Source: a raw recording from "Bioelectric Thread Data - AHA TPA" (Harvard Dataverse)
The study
The authors seed fibrin threads with human iPSC-derived cardiomyocytes (WTC-GCaMP6f) and 5% cardiac fibroblasts, meant to carry excitation between pieces of heart tissue. The dataset concerns electrical and calcium-handling properties under different fabrication conditions.

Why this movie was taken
One of repeated, non-independent trials on one thread, unpaced or paced at 0.5-2 Hz. Here pacing is 1.5 Hz, site logged as "top right": 12 trigger pulses, first at 0.29 s, then every 0.667 s; a pulse does not imply a response. RPMI/B27 culture is inferred from file names. Four panels show one field. Top: voltage dye (di-4-ANEPPS), raw left, -dF/F right (0-2%), dominated by motion and vibration, not a reliable voltage readout. Bottom: GCaMP6f, raw left, dF/F right (0-15%; black-purple-orange-pale yellow, brighter is higher calcium). Channel identities are inferred. 60 µm per pixel before 2x enlargement; 409 frames of 20 ms (averaged from 1 ms), 0-8.18 s, the whole recording. Change is against a running baseline (2 s top, 4 s bottom), lightly smoothed, damped in dim areas. Motion is uncorrected; glow beside tissue may be scattered light. Use of a contraction blocker is not recorded.

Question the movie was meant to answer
Does calcium in the thread change during 1.5 Hz pacing, and if so where, when and with what relation to the stimuli?

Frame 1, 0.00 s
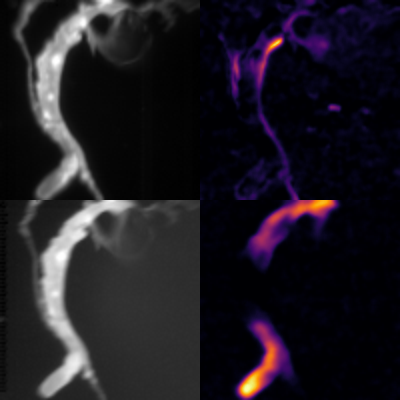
The thread is a small engineered heart tissue: iPSC-derived cardiomyocytes, with a few fibroblasts, seeded on fibrin. In cardiomyocytes generally, an action potential opens L-type calcium channels, the entering calcium triggers further release from the sarcoplasmic reticulum, and the rise drives contraction before SERCA and sodium-calcium exchange clear it. Gap junctions pass excitation to neighbouring cells, so a well-coupled thread should carry it along its length. GCaMP6f reports the calcium step, with a lag behind voltage. Pacing at 1.5 Hz will test whether the cells follow each pulse, and whether the whole thread does so together.

The thread is already active 0.29 s before the first logged pulse. Calcium is raised in two separate stretches, the upper arch and the lower bend with its blunt side branch, strongest at that branch's tip. The segment between them sits near or below its baseline, although it is bright in raw fluorescence, so tissue is present there. These cells may be quiescent, poorly coupled, or at another phase of their cycle. Pacing begun before the recording is the likelier source: in an unpaced recording of the series the thread stays silent for 6 s before a single spontaneous beat. One frame cannot tell whether calcium is rising or falling, nor whether the two ends are linked. The voltage panel's edge-hugging signal looks like motion, so it cannot settle this.

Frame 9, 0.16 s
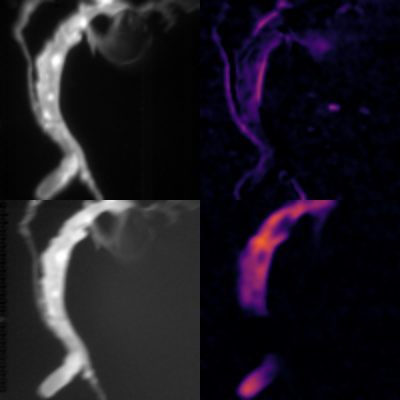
A calcium wave is travelling down the thread before any logged pulse. Cells at the far end of the upper arch, strongest at the start, are now losing calcium, while cells further down are newly raised and the peak has moved to the arch's shoulder. The leading edge advances steadily over about a fifth of the visible thread into the formerly dark middle. That is about 1 cm/s at 60 µm per pixel, or 2 cm/s if the logged 12 mm field spans one panel; either need not equal electrical conduction velocity.

The lower bend clears in the same direction, from its upper end toward the branch tip, which stays raised longest but dims. It is probably the tail of an earlier wave, with cells returning calcium to the sarcoplasmic reticulum or extruding it. The dark gap shifts downward between the two, so its cells were probably between beats, and the quiescent or uncoupled readings now look unlikely. Smooth spread favours excitation through coupled cells, though staggered local pacemakers remain possible. Travel from the stimulated end favours earlier pacing as the trigger: the one spontaneous beat in an unpaced recording of the series starts in mid-thread and spreads both ways.

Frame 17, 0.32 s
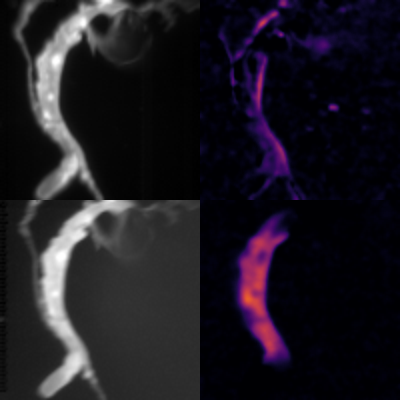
The same calcium wave has crossed the middle of the thread and reached the junction with the side branch. Its front covers another fifth of the visible thread, on average at the same pace as before, but not evenly. Just above the bend the outer side is held up while a narrow tongue runs ahead along the inner margin, roughly 25 ms in front, and then the full width of the next stretch fills in almost at once. This fits a locally weaker or longer path on the outer side, bypassed along the inner one. The formerly dark segment responds strongly, which confirms that it was only waiting its turn. Behind the front, the shoulder stays raised as the arch's far end returns to baseline, so each cell's transient is long compared with local front arrival, and one wave now spans about two thirds of the thread.

The branch tip is dark as the new front approaches, fitting its reading as the tail of an earlier beat.

The first pulse, at 0.29 s, falls during this passage and cannot have launched it. The arch keeps declining with no fresh rise, but 30 ms is too soon to call non-capture, given the lag of calcium and GCaMP6f.

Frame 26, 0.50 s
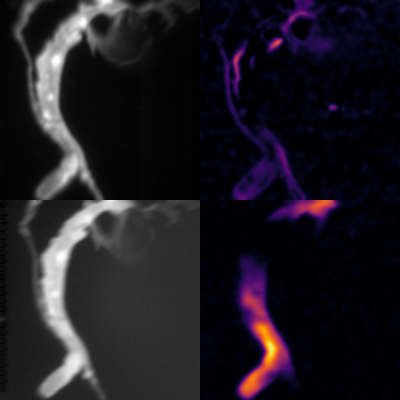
The thread starts a second calcium wave while the first is still finishing. At the arch's far end, calcium begins to rise between 0.36 and 0.38 s, then spreads roughly a fifth of the way down the thread by 0.50 s, about as fast as before. The rise starts about 80 ms after the first pulse, near the logged "top right" site. That fits capture, with the delay covering activation, any conduction from beyond the view, calcium release and GCaMP6f lag. One coincidence cannot exclude a beat already under way on its own rhythm.

The first wave turns into the side branch and reaches its tip by about 0.40-0.44 s, so the branch is coupled to the thread. Calcium peaks at the bend, though dF/F cannot rank regions by absolute calcium. The shoulder meanwhile falls to the display's baseline, presumably through SERCA and sodium-calcium exchange, leaving cells ahead of the new front excitable again. That baseline is a running one, so it need not mean full rest. The two-wave pattern resembles the opening frame, supporting its reading as successive beats.

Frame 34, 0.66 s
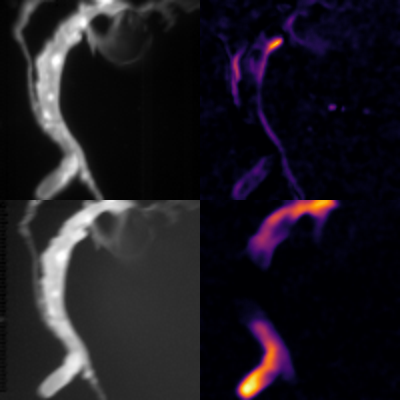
The second wave travels down the arch while the first drains out through the bend and branch. Its front advances another fifth of the thread to just past the shoulder, at the same speed as before, and the first wave's trailing edge retreats at a similar rate. A short low-calcium gap, again about a fifth of the visible thread, persists between them, so cells there have probably regained excitability shortly before the next front arrives.

Calcium at the arch's far end keeps building until about 0.65 s, nearly 0.3 s after its first rise. This slow upstroke is probably shaped by release, clearance and GCaMP6f kinetics together. The peak of the first wave moves from the bend to the branch tip, which is still raised.

The pattern closely matches the opening frame, about 0.66 s earlier and near the pacing interval. The thread therefore already had this rhythm and phase before the first logged pulse. Stimulation already running is the likeliest reason: paced trials of this series at 0.5 and 1.3 Hz also open in phase with their own trains, while the unpaced thread is almost silent. The delay after one pulse is therefore not evidence that capture began here.

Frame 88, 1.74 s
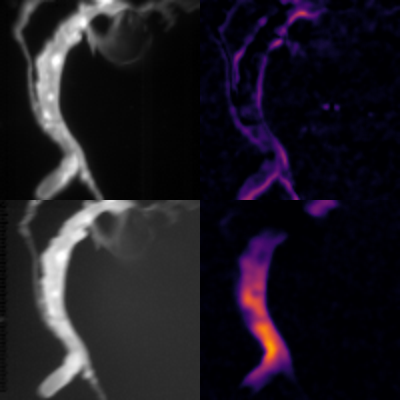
The thread keeps beating at the pacing rhythm, launching one calcium wave per pulse and carrying each from the arch through to the side branch. The pulses at about 0.96 and 1.62 s are each followed by a new rise at the arch's far end, visible by 1.08 and 1.74 s. Those two states nearly match, as do 0.66 and 1.32 s, so the cycle repeats every 0.67 s with no alternation between strong and weak beats.

A wave needs roughly 0.7 s to travel from arch to branch, slightly longer than one cycle, so each new wave starts before its predecessor reaches the tip. The branch tip is almost back to its running baseline by 1.58 s, before the next front enters it, so cells there regain excitability between beats at this rate.

Not all cells follow. A small patch on the thin side strand next to the arch gives one slow transient, from about 1.0 to 1.6 s, out of step with the passing waves. These cells probably beat on their own, uncoupled from the thread.

Steady 1:1 timing fits capture. Because this rhythm continues the pre-pulse one, earlier pacing seems likelier than a matching intrinsic rate.

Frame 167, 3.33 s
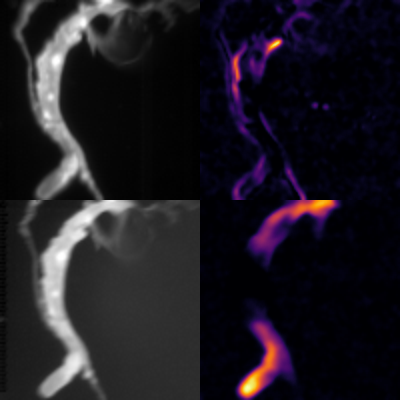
The thread stays locked to the pulses: five pulses in, it sends the same calcium wave down the same route, with no visible weakening or alternation. Its state at 3.33 s nearly matches 2.67 and 0.66 s. After the 2.96 s pulse, the arch's far end is still quiet at 3.01 s and raised by 3.09 s, and across the five pulses the rise follows by 83-86 ms each time. An unpaced rhythm would have to match 1.5 Hz within a few tenths of a percent to avoid visible drift, so capture is increasingly likely, though not proven.

The inner margin again leads at 2.91 s, by about 25 ms just above the bend, so that tongue is a stable feature. The outer side is slower there on every pass, which suggests locally weaker coupling or poorer alignment more than a shorter path alone. Two small patches respond weakly on each pass and coincide with bright raw spots, so high baseline fluorescence probably dilutes their dF/F; the wave shows no obvious hold-up there.

Higher on the side strand, another small patch gives a single slow transient from about 1.9 to 2.5 s, again outside the thread's rhythm.

The branch tip, now raised, had cleared by 3.01 s.

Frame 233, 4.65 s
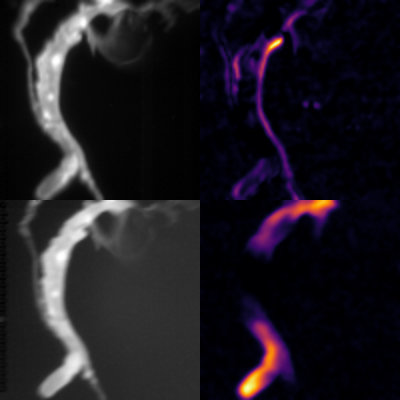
The thread holds 1:1 rhythm through seven pulses, with no visible fatigue or alternation. Its state at 4.65 s nearly repeats 3.33 s; the leading and trailing edges lag slightly, as expected for a phase about 13 ms earlier. After the 4.29 s pulse, the arch's far end is dark at 4.33 s and raised by 4.41 s, with the rise still about 84 ms after the pulse. Over six cycles the delay has varied by only a few milliseconds, so an unpaced rhythm would need to match 1.5 Hz to about 0.1%, strengthening the case for capture, though not for when it began.

The branch tip rests only briefly: it is faintly raised at 4.23 s, dark at 4.33 s and active again by 4.49 s. Its calcium is visibly raised for about four fifths of each cycle, so SERCA and sodium-calcium exchange have little time to spare. Relaxation is probably already incomplete. In a 0.5 Hz recording of the series each transient takes more than 1 s to fade and is about twice as large, while here the raw GCaMP6f signal between beats sits some 3-10% higher. The running baseline hides that raised floor.

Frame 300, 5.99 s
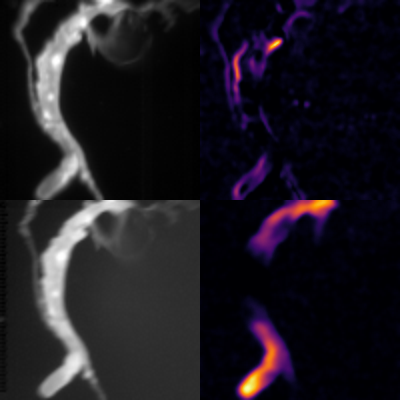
The thread still answers every pulse, nine so far, with the same calcium wave and no visible fatigue or alternation. Its state at 5.99 s closely repeats 5.33 and 4.65 s. The arch's far end is quiet just after the 5.62 s pulse and raised by 5.75 s, with the rise at the same 83-87 ms delay. The inner-margin lead and the two weak patches recur too, so they probably belong to the tissue rather than to individual beats.

At 5.65 s one wave covers about two thirds of the visible thread, from the upper arch almost to the junction. Each site's calcium stays visibly raised for some 0.5 s of each 0.67 s cycle. Release and clearance therefore outlast local front arrival, with GCaMP6f kinetics probably stretching the signal.

Beyond the arch's far end, near the stimulated side, a wisp of tissue gives one separate slow transient from about 5.3 to 5.9 s. It does so once while the thread beats repeatedly, so those cells are probably not coupled to the thread or captured by the pulses.

The voltage panel's edge signal broadly recurs with the beat, differing in detail between 5.33 and 5.99 s. Beat-locked contraction therefore probably dominates it, with some unrelated vibration added.

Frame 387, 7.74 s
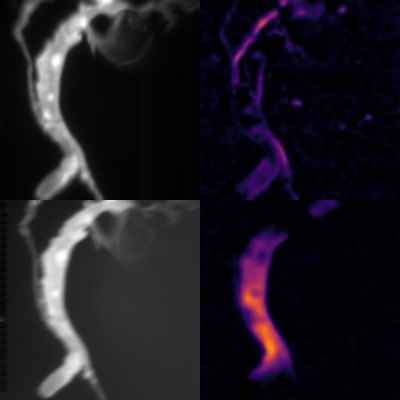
The thread has followed all 12 pulses to the end of the train, still sending one calcium wave per pulse from the arch to the side branch, with no visible fatigue or alternation. Its calcium at 7.32 s matches 5.99 s two cycles earlier, and 7.74 s nearly repeats 7.08 s. After the final pulse, near 7.63 s, the arch's far end is quiet at 7.66 s and newly raised by 7.74 s, while the preceding wave occupies the middle and is just entering the branch. The branch tip has cleared at 7.66 s.

The delay stays at 83-87 ms for all 12 pulses over 7.3 s, so an independent rhythm would need to match 1.5 Hz to about 0.1%, and capture is very likely. The recording ends before the next beat is due, so it cannot show whether beating continues without pulses.

The side-strand patch beats again, from about 6.3 to 6.8 s, some 5 s after its first transient. Its slow pace beside a thread beating every 0.67 s supports independent, uncoupled cells.

The voltage panel's edge signal also matches at 5.99 and 7.32 s and shifts from outer to inner margin within the cycle, as beat-locked contraction would.

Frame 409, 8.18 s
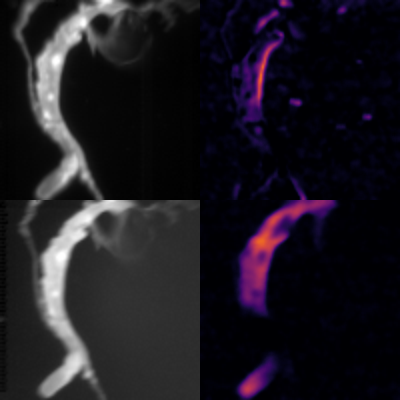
The thread carries its twelfth paced beat down the arch while the eleventh drains through the side branch. Calcium peaks at the bend near 7.88 s, then at the branch tip near 8.0 s, and clears from above downward. The new front advances at the same speed as every earlier one, with a gap of low calcium about a sixth of the visible thread ahead of it. The recording ends before this last wave reaches the branch.

The final state, with the arch's far end declining, the shoulder brightest and the branch tip still raised, fits the description at 0.16 s, twelve cycles earlier. The pre-pulse wave was therefore already in phase with the train, making earlier, unlogged pacing by far the likeliest origin; chance alignment of an intrinsic beat is improbable.

The edge signal in the voltage panel moves down the inner margin roughly with the wave, supporting propagated contraction.

So calcium does change: one travelling wave per pulse, starting about 85 ms afterward, very likely captured. This movie has no unpaced interval. In an unpaced recording of the series the thread stays silent for 6 s, then gives one spontaneous beat that starts in mid-thread, unlike any wave here.

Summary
The thread works as a chain of coupled cardiomyocytes. In such cells generally, excitation opens L-type channels, triggers sarcoplasmic reticulum release, and passes to neighbours through gap junctions, while SERCA and sodium-calcium exchange clear the calcium. Here GCaMP6f shows calcium travelling from the arch, through the bend, to the side-branch tip. At 0.00 s one wave occupies the arch and the tail of another drains through the bend and branch. The first rise after a logged pulse begins at the arch's far end at about 0.37 s, and the cycle then repeats every 0.667 s to 8.18 s. The front needs about 0.7 s to reach the tip, so successive waves share the thread (0.50, 1.74, 5.99 s). The kymograph across the bend shows the tail of one wave and then twelve near-identical ones: one launched before the first pulse, then eleven following pulses. The twelfth paced beat is still on its way at the end. There is no alternation, failure or fatigue. Small patches on the thin side strand and beyond the arch beat once or twice on their own, out of step with the thread (about 1.0, 1.9, 5.3 and 6.3 s).

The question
Yes, calcium changes throughout the thread and side branch, as one travelling wave per pulse. Each begins at the arch's far end, near the logged stimulus site, 83-87 ms after its pulse for all twelve pulses. The frames at 0.50, 1.74, 5.99 and 8.18 s show where; the kymograph shows the steady timing. Capture is very likely, because phase stays locked to within a few milliseconds. The thread was already beating in phase before 0.29 s, so the logged train did not start the rhythm; pacing was probably already running. Other recordings of the series support this: unpaced, the thread is silent for 6 s and then beats once from mid-thread; paced at 0.5 Hz, it beats once per pulse from the arch. The motion-dominated voltage panel cannot confirm excitation.

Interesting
The thread propagates slowly, and more slowly at this rate. The front moves at about 1 cm/s at 60 µm per pixel, or 2 cm/s if the logged 12 mm field spans one panel. Both are below 3.7-24 cm/s on other cardiomyocyte-seeded fibrin microthreads [PMC6004416] and 9-11 cm/s in one set of iPSC-cardiomyocyte monolayers, which also slowed from 0.5 to 1 Hz [PMC7844414]. In the 0.5 Hz recording of this series the same journey takes 0.49 s instead of 0.69 s. Incomplete recovery of excitability is the likely cause of the slowing; sparse gap junctions or poor alignment may explain the low base speed. A fixed length scale, motion-corrected voltage mapping and connexin-43 staining would test this.

Cells stay raised for about 0.53 s of each 0.67 s cycle, and relaxation is probably incomplete. At 0.5 Hz transients are about twice as large and take more than 1 s to fade, while at 1.5 Hz raw fluorescence between beats is some 3-10% higher, a floor the running baseline hides. GCaMP6f contributes: its off half-time in vitro is 63 ms at 37 °C but 288 ms at 20 °C [PMC5138832]. Pacing in steps up to 3 Hz with a faster or ratiometric indicator, with and without partial SERCA inhibition, would show whether alternans or block appears.

Just above the bend, calcium leads along the inner margin by about 25 ms on every beat (noted at 0.32 and 2.91 s) while the outer side is held up. The 0.5 Hz recording shows it too. I am fairly sure it belongs to the tissue, unsure why: a better-coupled track or a shorter path. Pacing from the branch end and histology would help separate geometry from tissue structure.

